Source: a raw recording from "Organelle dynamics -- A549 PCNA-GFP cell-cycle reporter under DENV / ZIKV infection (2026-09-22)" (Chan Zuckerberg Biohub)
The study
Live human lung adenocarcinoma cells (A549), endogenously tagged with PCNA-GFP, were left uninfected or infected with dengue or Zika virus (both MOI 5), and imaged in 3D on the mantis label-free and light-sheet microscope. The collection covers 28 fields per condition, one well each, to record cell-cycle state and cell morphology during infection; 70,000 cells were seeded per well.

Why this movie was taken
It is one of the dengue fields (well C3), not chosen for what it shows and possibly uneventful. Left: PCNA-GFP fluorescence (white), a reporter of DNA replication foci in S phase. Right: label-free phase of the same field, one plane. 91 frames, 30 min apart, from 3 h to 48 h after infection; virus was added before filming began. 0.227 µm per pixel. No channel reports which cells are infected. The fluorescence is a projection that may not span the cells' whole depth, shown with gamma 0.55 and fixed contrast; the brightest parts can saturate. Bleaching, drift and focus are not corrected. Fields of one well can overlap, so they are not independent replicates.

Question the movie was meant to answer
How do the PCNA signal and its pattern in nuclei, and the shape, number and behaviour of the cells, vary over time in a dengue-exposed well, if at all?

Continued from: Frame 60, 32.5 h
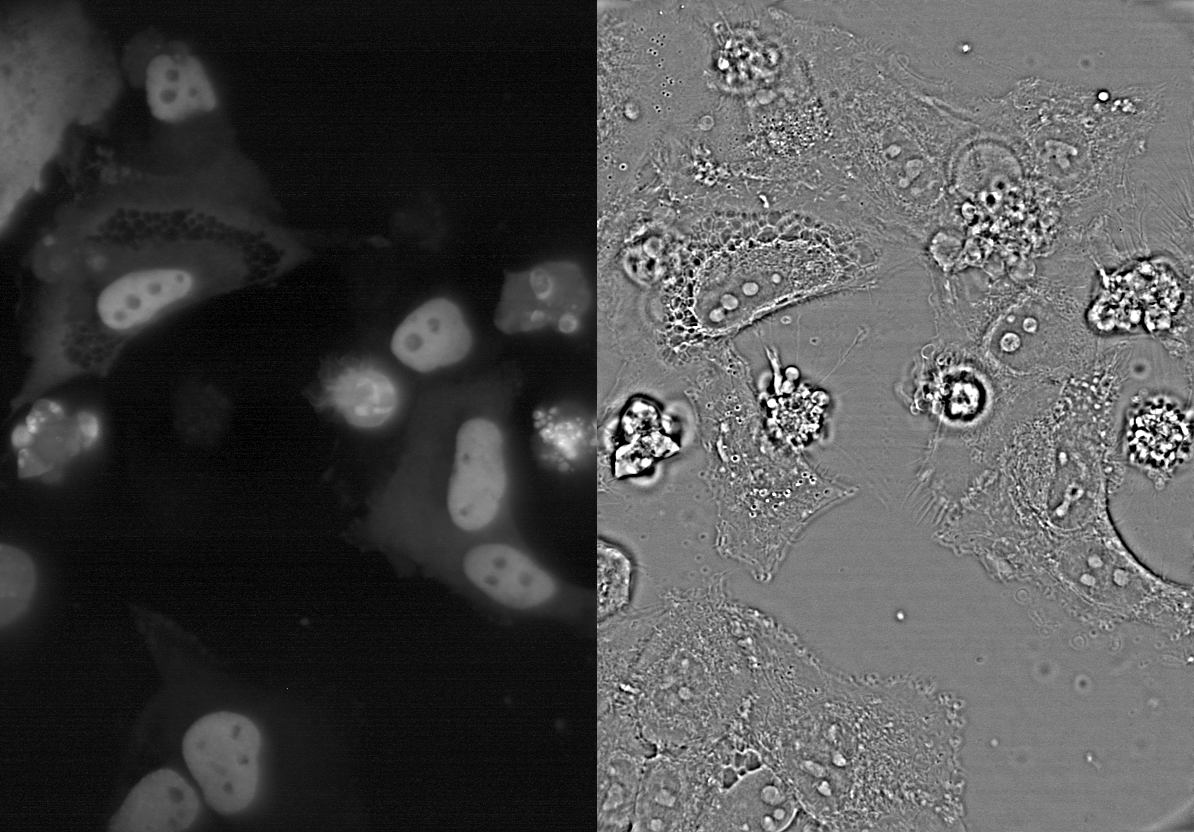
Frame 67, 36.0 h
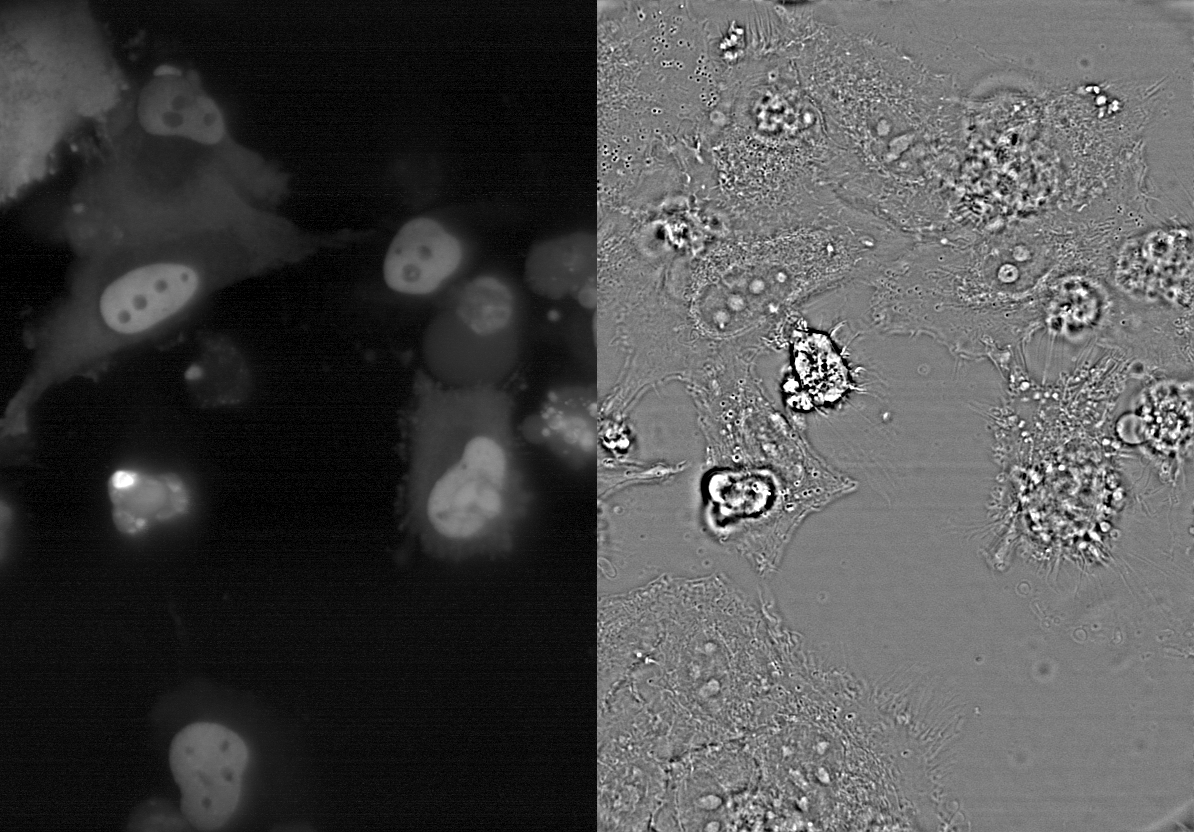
The vacuolated cell recovers, so vacuolation was not a commitment to death. Its honeycomb thins by 33.5 h and is gone by 34.0 h, while the nucleus stays smooth and regains a fuller oval. The swollen compartments probably shrank or fused with the surface; reversal within 2.5 h suits a transient ion or fluid imbalance in ER or endosomes better than terminal damage, though dengue could still be the trigger.

Other cells fail. The bottom pair's lower cell loses its intact nucleus and blebs by 34.0 h, 12 h after its S phase ended, so it dies without ever dividing. Its partner stays smooth 10 h after S phase, a second prolonged G2. Between 35.5 and 36.0 h the elongated cell beside the arc contracts, its companion's nucleus is drawn beneath it, and a blebbed mass with folded PCNA and retraction fibres remains; whether one or both are dying is unclear. The top nucleus dims by 36.0 h as nearby cytoplasm brightens, suggesting a leaking envelope; persisting nucleoli argue against mitosis.

The central corpse balloons and dims by 35.0 h, fitting late membrane failure. No nucleus shows clear replication foci.

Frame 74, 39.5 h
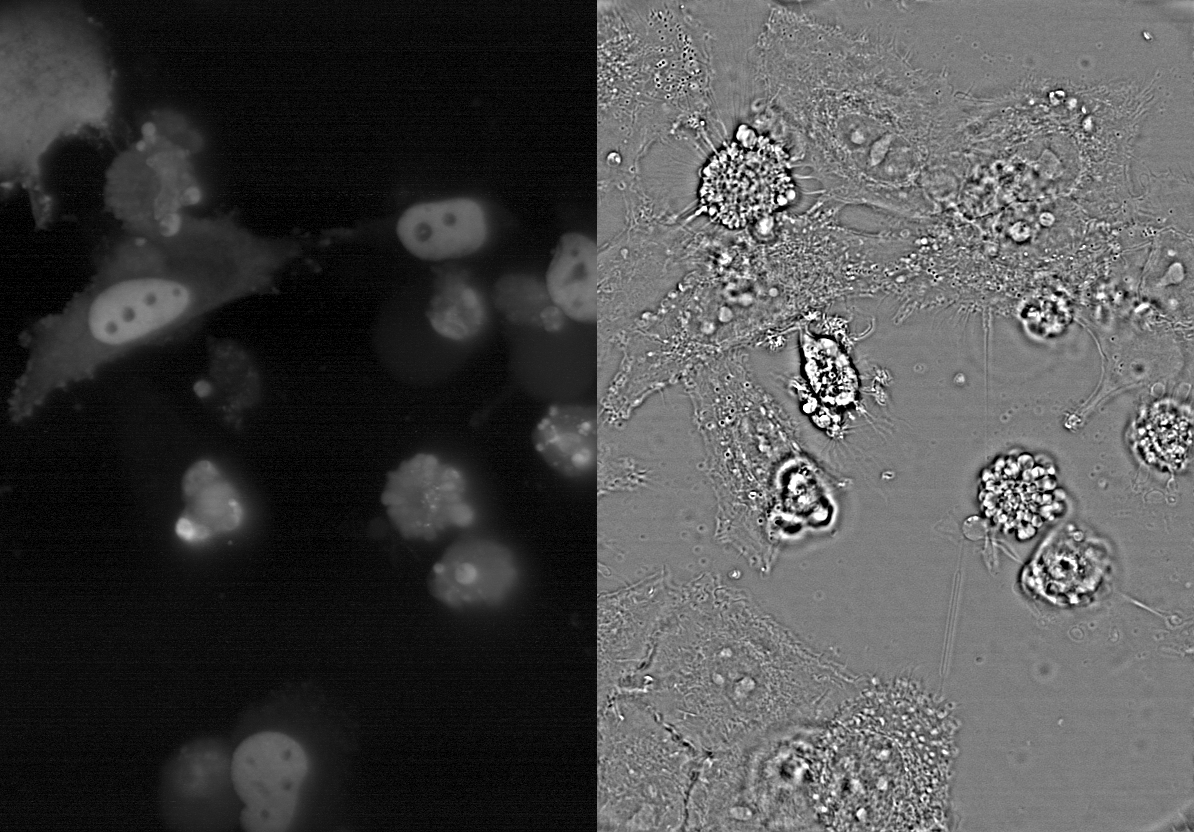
Two more cells die, and the first settles what happened beside the arc. The mass there is two overlapping cells: by 38.0 to 38.5 h a dying, dimmer body with a bright PCNA remnant separates, while the elongated cell still has a smooth, curved nucleus in spread, granular cytoplasm. That cell then collapses quickly. By 39.0 h it is round and blebbed around a shrunken PCNA mass, and by 39.5 h PCNA fills the body, so the apoptosis-like sequence repeats. Its foci were last clear at 25.5 h, so it too dies some 13 h later without dividing. Dying beside a corpse could mean shared infection or local stress.

The top cell keeps its nucleus and nucleoli through 39.0 h, so any envelope leak was at most partial; by 39.5 h it is a blebbed sphere on retraction fibres, with PCNA spread through it.

The formerly vacuolated cell keeps a smooth nucleus, supporting genuine recovery. A bottom cell with an intact nucleus becomes densely granular, possibly early stress. No replication foci or mitosis are visible among the survivors.

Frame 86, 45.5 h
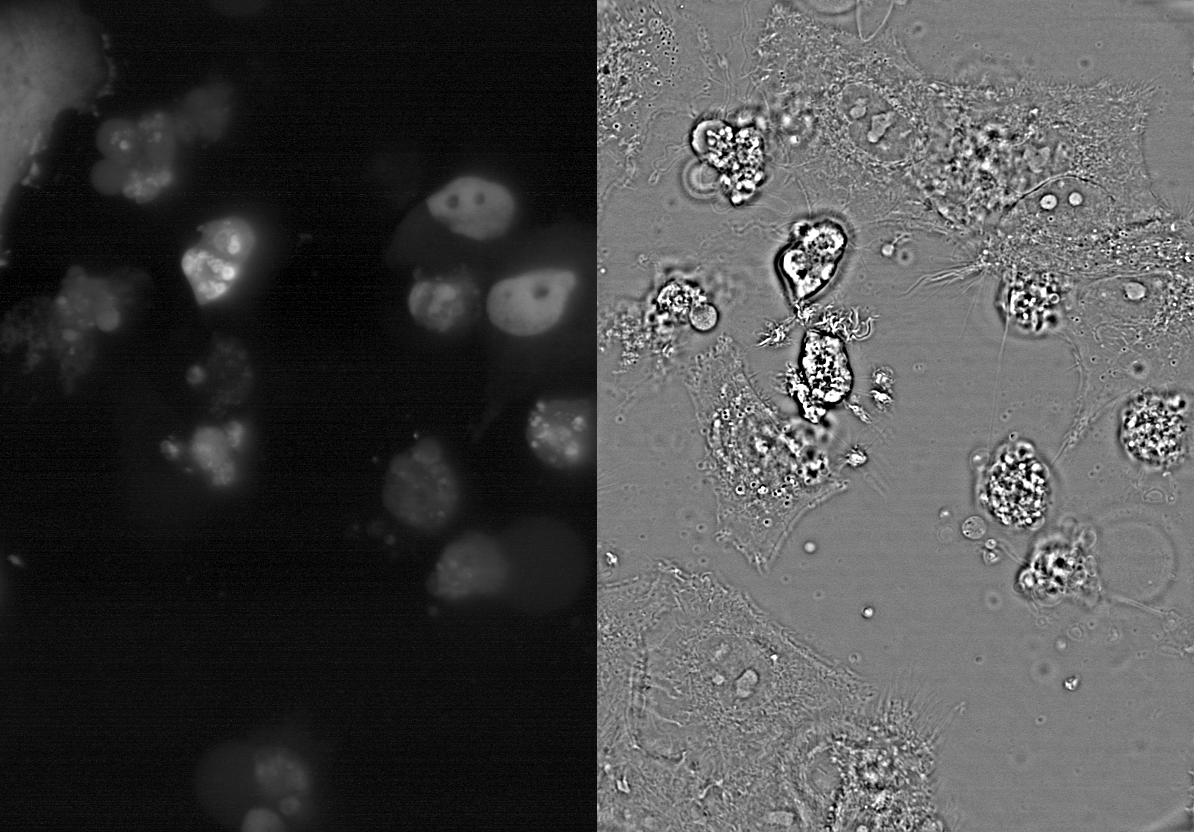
The formerly vacuolated cell dies, so its earlier recovery was real but temporary, and reversing the vacuoles did not resolve whatever stressed it. It is still spread around a smooth nucleus at 40.5 h, some 36 h after its birth and without one visible round of replication. By 41.0 h it is contracted and blebbed around a shrunken nucleus; by 41.5 h it is round with clumped PCNA, and by 42.5 h PCNA sits in bright globules, fitting apoptotic fragmentation, before the body compacts. The granular remains of a neighbour that died at 27.0 h, long overlapped by this cell, stay behind, so they had not been taken inside it.

The cell that collapsed at 39.0 h stops blebbing and is a smooth sphere by 40.0 to 40.5 h, then dims and turns granular from 43.5 h. The corpse below it grows a large, PCNA-containing balloon from 41.0 to 41.5 h, suggesting late membrane failure.

The granular bottom cell's nucleus, smooth at least 14 h after S phase, slips out of view, fate unknown. A reporter-poor cell under another corpse is vesicle-rich but still spread. Two surviving neighbours keep smooth nuclei with clear nucleoli; one is the once-lobed daughter of the 16.5 h mitosis. Neither shows foci or divides. Dengue remains a plausible, unproven cause.

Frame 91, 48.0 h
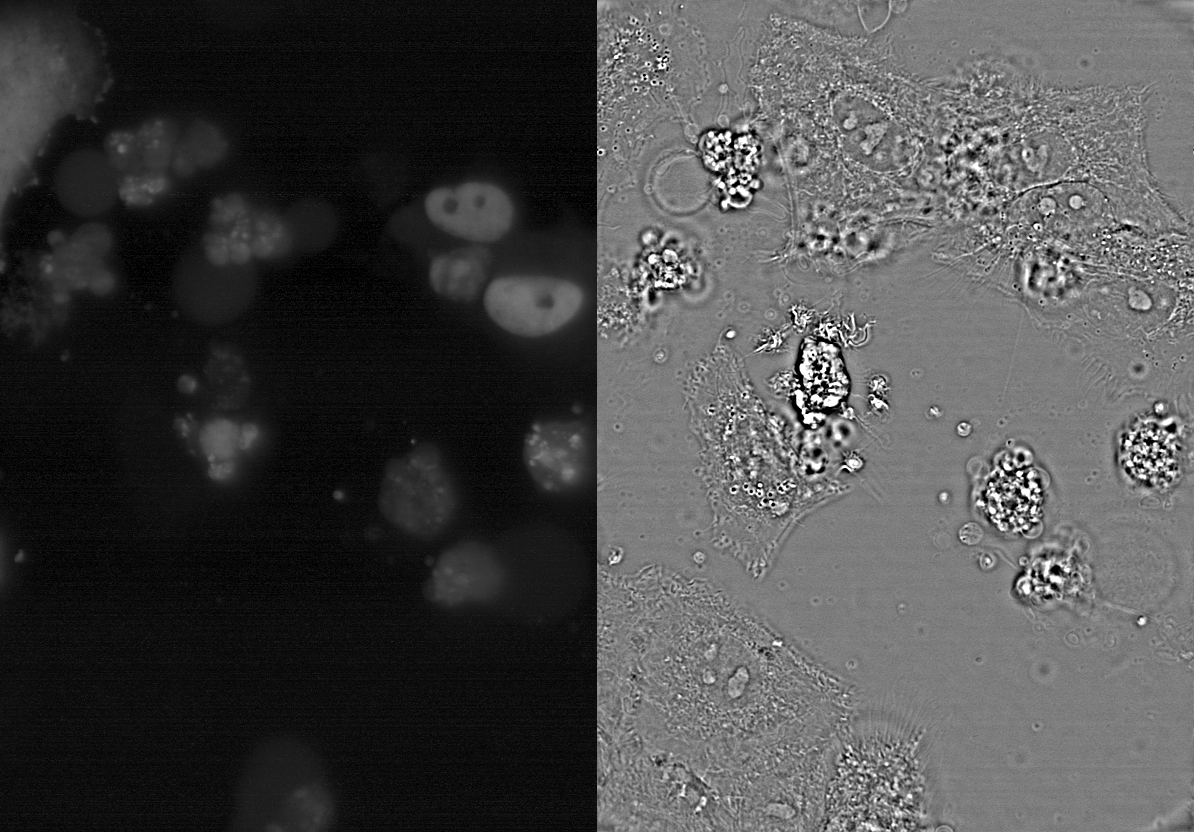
The formerly vacuolated cell's corpse loses its membrane barrier, about six hours after it collapsed. It loosens and rounds by 46.5 h. By 47.0 h two smooth balloons have swollen out, dim PCNA fills them, and the globules fade sharply. Water entry through a failing membrane, with protein leakage, fits this secondary necrosis. An older corpse near the upper cells grows a similar balloon more gradually, from 45.5 to 46.5 h.

No further cell clearly dies. The two PCNA-positive survivors with nuclei in view keep smooth PCNA and clear nucleoli; one draws in its trailing edge and shifts toward the other, so it is still motile. A cropped cell at the corner stays spread with PCNA through its cytoplasm. Reporter-poor cells remain spread, including the vesicle-rich one, but their cycle stage is unreadable.

Over the movie, cells in this field first replicate and divide, then die asynchronously from 17.5 h, and tagged survivors show no clear S phase or mitosis late on. Three uninfected fields of the same experiment keep replicating and dividing to 48 h without such losses, so light or culture stress alone is a less likely cause, and dengue more likely. With one well each and no infection marker, this is not proof for any cell.

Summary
PCNA-GFP marks the clamp that tethers DNA polymerase. It forms foci in S phase, lies smooth in G1 and G2, and spreads through the cell when the envelope opens at mitosis. Early on, this cycle runs normally. Cells divide from 3.5 h, and cells seen finishing S phase divide about 1.5–3 h later. Daughters rebuild PCNA-filled nuclei, and some re-enter S phase about 7 h after division (11.5–12 h). The last clear mitosis of a PCNA-positive cell is at 16.5–17.5 h, although some such cells still enter S phase until about 25 h. Reporter-poor cells still divide at 29.5 and 31.0 h.

At 17.5 h three cells collapse together, two of them from S phase. More follow from 23.5 h, asynchronously. Most go through nuclear shrinkage, blebbing and PCNA fragmentation or release, which fits apoptosis; many corpses later balloon and dim, probably as their membranes fail. Three PCNA-positive cells fill with vacuoles: one leaves view, one dies at 30.5 h after about 5 h, and one clears its vacuoles by 34 h and dies at 41 h. At 48 h, two clearly PCNA-positive cells with intact nuclei and several reporter-poor cells remain among corpses.

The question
The movie partly answers it. PCNA patterns and cell behaviour clearly change: foci and divisions early (3.0 and 14.0 h), mixed cycling and corpses by 22.0 h, only smooth intact nuclei among collapsing and vacuolated cells at 32.5 h, and mostly corpses with few PCNA-positive survivors at 48.0 h. The area covered by cells and remains rises to roughly 80% near 25 h, then falls to about 63%. In three uninfected fields of the same experiment it rises to 95–100%, foci and mitoses continue to the end, and no such build-up of corpses is seen; two other dengue fields do accumulate corpses. Light or culture stress alone therefore explains the deaths poorly, and an effect of infection is likely. It is not proven: there is one well per condition, fields may overlap, no marker identifies infected cells, and cells cross the field edges, so death rates cannot be measured. Bleaching makes falling PCNA brightness unreliable as a measure of protein amount.

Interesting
1. Vacuoles filled one cell's cytoplasm and cleared within about 2.5 h, and the cell died some 7 h later, having shown no S phase in the roughly 36 h since its birth. This could be transient swelling of ER or endosomes. Vacuole-packed cells also persist to 48 h in uninfected fields, so vacuoles alone do not signal dengue. Live ER and endosome markers, followed by staining for dengue protein, would test it.

2. Spread survivors at 48.0 h are mostly reporter-poor, and the late mitoses are in reporter-poor cells, whereas PCNA-positive cells predominated at 22.0 h. Tagged cells survive and divide to 48 h in uninfected fields, so light damage to tagged cells is not enough by itself; the two groups may differ in infection or origin. Confidence is low: counts are small, cells move in and out, and at least two reporter-poor cells died. Staining both groups for viral antigen would test this.

3. Three PCNA-positive cells stayed in interphase for about 12 to 14 h after their main S phase, against 1.5–3 h earlier; two then died and one left view. Some nuclei also lost fine foci after only 3.5–5.5 h, or turned granular again hours later. This suggests G2 delay, with moderate confidence, and perhaps disturbed replication, with low confidence because changes of imaged depth can mimic it. Cyclin B1, EdU and γH2AX labelling, with viral antigen and uninfected controls, would test it.

